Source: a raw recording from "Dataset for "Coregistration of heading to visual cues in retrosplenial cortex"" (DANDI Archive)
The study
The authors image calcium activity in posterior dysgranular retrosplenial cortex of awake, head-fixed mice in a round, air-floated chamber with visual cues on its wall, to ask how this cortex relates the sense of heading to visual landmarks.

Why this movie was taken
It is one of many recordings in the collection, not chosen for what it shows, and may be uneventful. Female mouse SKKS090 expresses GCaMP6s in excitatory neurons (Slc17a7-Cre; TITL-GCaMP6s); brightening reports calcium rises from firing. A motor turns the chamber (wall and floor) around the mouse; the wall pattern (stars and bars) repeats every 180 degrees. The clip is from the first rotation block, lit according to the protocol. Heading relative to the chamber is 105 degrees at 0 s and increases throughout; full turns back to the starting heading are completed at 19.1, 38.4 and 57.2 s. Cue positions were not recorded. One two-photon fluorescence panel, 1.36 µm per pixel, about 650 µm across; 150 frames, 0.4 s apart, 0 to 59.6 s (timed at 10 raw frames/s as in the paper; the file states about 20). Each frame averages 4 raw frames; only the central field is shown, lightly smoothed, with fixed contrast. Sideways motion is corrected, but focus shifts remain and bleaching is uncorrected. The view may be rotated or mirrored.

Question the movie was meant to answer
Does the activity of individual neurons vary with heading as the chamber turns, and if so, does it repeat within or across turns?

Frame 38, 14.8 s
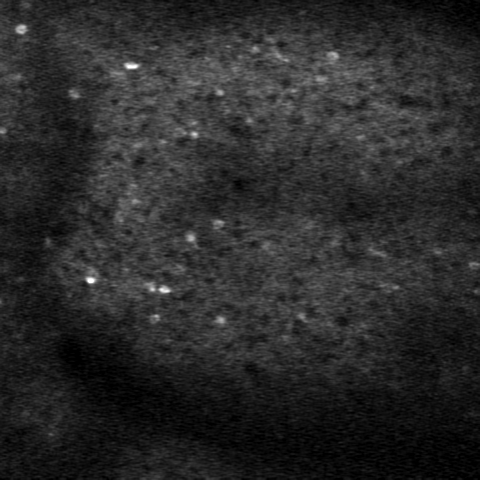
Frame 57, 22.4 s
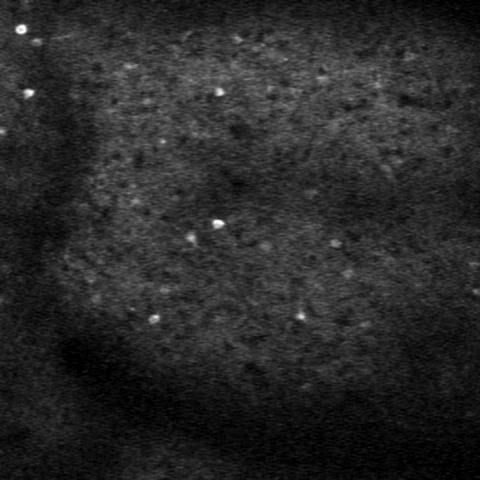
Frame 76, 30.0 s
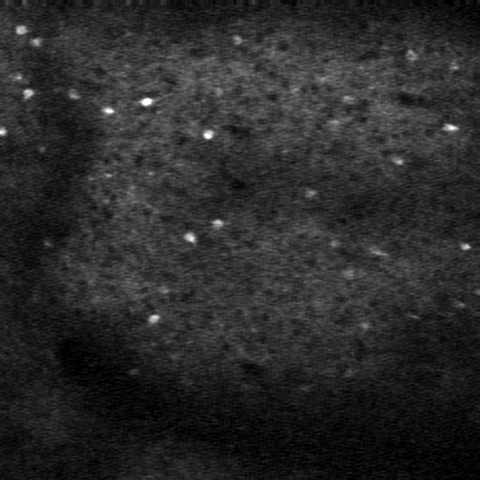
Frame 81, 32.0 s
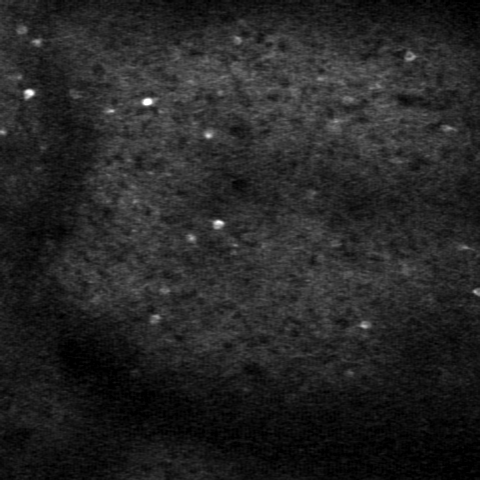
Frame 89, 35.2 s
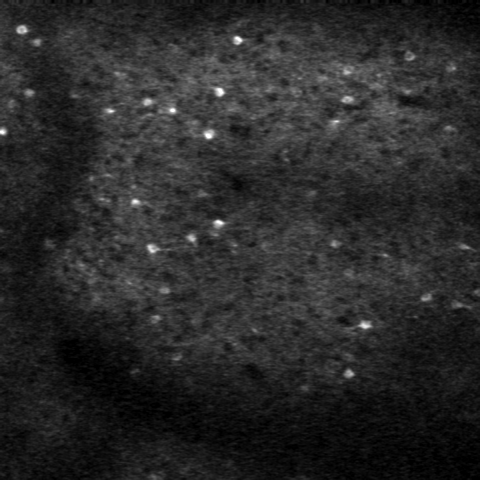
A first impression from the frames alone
Cells join one by one and then stay visible: a one-way build-up of a persistent active set. Seen: the ring cell appears at about 13.2 s, the upper mid-field cell by about 20 s, the upper-centre partner at 24-28 s, and the process-bearing and lower-field cells at about 33-35 s. Each stays visible through most or all later headings, while most first-turn cells vanish. This is a staircase rather than one switch at a single focus shift. Inference: either neurons enter long-lasting firing one after another in a changing brain state, or slow drift brings cells into the plane in order of depth. GCaMP6s clears over seconds, so one burst cannot explain 25 s of brightness. Continued firing, resting brightness of an overfilled cell, or drift is needed.

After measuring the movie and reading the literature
Neurons seem to join in and stay bright
Eleven bright brain cells appeared in turn and stayed lit in this one-minute movie, but a slow focus change accompanies the build-up; a real switch-on at unchanged focus is supported in only two of them, and none of five other movies repeats the imbalance.

The deciding test, matching each frame to a z-stack and following the cells into later blocks, cannot be run. The nearest available test came out against persistence as a finding, and comes first. No build-up cell has more than 17% of its bright frames in a background state that was also sampled while it was dark; for 8 of 11 it is 0-4%. Whether these cells would have looked lit in the earlier plane is unknown.

What is seen is solid. Of 58 bright cells, 11 are dark at first and lit at the end; one does the opposite. The five named cells behave as described, although the lower cell lights by 26 s, several dim on the way, and the total number lit falls before it rises. It is a change of membership, not a simple accumulation.

The tissue around them also changes. With active cells masked, its texture drifts in one direction, mainly at 35-45 s, without sideways shift, so the imaging depth probably moved. Drift components fit 9 of 11 build-up cells beyond chance, but also 27 of 47 other cells, so this is suggestive only. The lower cell's brightness jitters with the background and once falls 72% in 0.4 s, faster than the indicator can clear.

Two cells support genuine onsets. The right-hand partner is dark at 22.8 s and bright at 31.6 s with nearly identical surroundings; the process-bearing cell is dark at 28.4 s, bright at 35.2 s in closely similar surroundings, and rises about sevenfold in 0.8 s together with a neurite. The ring cell remains uncertain: its pre-onset ring is seen by eye but not supported by the dark-centre measure, and its silent and bright surroundings match only at 0.82.

That lasting brightness means continued firing is inferred. Three of the five cells are clipped in over half of their soma pixels late in the movie, so flat plateaus and heading independence cannot be claimed for them. Brain state, rotation and intrinsic mechanisms are untested.

None of five other movies repeats the imbalance, two of them from the same mouse; cells bright for 20 s or more occur in all five, at similar or higher rates. The source text searched does not describe a build-up and registers sideways motion only. The nearest paper opened, PMC7318612, shows apparent activity changes caused by focus shifts. I conclude that ordinary staggered activity plus a focus change is the best account, and that no general recruitment process is shown.

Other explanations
1. Focus drift as the whole explanation, about 25%. For: evidence above; three cells ((301,316), (375,84), (348,352)) have no plane-matched pair within 0.20. Against: the right-hand and process cells; many dark somata and vessels persist from 8-16 to 48-60 s; sudden process-cell onset.
2. Brain-state recruitment of a persistent set, without material focus effect, about 8%. For: staggered onsets and 11v1. Against: focus coupling, 0 of 5 repeats, no state signal available, the persistence test above.
3. One slowly clearing burst: against, 20 s or more of brightness with continuing fluctuations (ring, process).
4. Heading coding: not resolved; weak modulation after 38 s, but clipping and about one turn.
5. Overfilled or unhealthy cells: dark before onset argues against constant filling; nuclear filling cannot be judged in clipped somata.
6. Bleaching, splice or sideways motion: global mean steady at 37-45, shift at most 0.1 px.

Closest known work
Nearest opened: PMC7318612 (passages). Same: two-photon imaging in behaving mice, apparent activity changes over 60 s caused by focus shifts, opposite in neighbouring ROIs. Differs: synaptic boutons, running-linked, with a reference volume. Left as new: only a retrosplenial soma example in which most of a one-way staircase cannot be separated from focus, with 2 supported onsets.
PMC10082791 (source, opened): heading tuning; no build-up found.
PMC5604087 (opened): brief synchronous aberrant flashes in GCaMP6 lines; not staggered lasting brightness.
PMC5557927 (opened, keyword search returned nothing; abstract): retrosplenial sequences during movement; position-locked.
PMC8376248 (not opened; abstract): ensemble turnover in visual cortex across sessions and weeks.
PMC3535347 (not opened; abstract): late-spiking granular retrosplenial cells.
PMC11630621 (not opened; abstract): plateau potentials and persistent firing in prefrontal slices.

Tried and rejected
Measurements against my earlier reading: (a) Dim dark-centred rings before onset, seen by eye in a check for ring and process cells, fail the numerical test: ring-minus-centre exceeds the 95th percentile of random positions in 0 of 11 cells (0 of 5). Ring-minus-surround does exceed it in 6 of 11, including the process cell (98th) but not the ring (93rd; 95th) or right-hand cell (81st); this shows dim signal at the spot, not proven in-plane somata. (b) Although 4 of 11 cells have a dark/bright pair within 0.10, three are within 0.8 s of onset in a check, where three-frame smoothing makes neighbours alike; only the right-hand cell's is well separated there, and the process cell's separated pair comes from a check. (c) The surrogate drift test also flags 27 of 47 other cells, so it cannot prove drift. (d) A single drift coordinate first seemed to clear focus; three components showed otherwise. (e) Onset synchrony tracked background jumps in other4 and other5 (r=-0.68) but not other movies, so it is a poor negative control (main r=0.03). A check ended in an error on the left partner; earlier lines stand and a check reran the test.

Data handling: a single optical plane with focus shifts left in can create apparent recruitment; 4-frame averaging can blur fast onsets but not make lasting ones; fixed display contrast clips cells into plateaus; this is 600 of 7550 raw frames, and an excerpt ending at 60 s makes 'stays lit' look permanent.

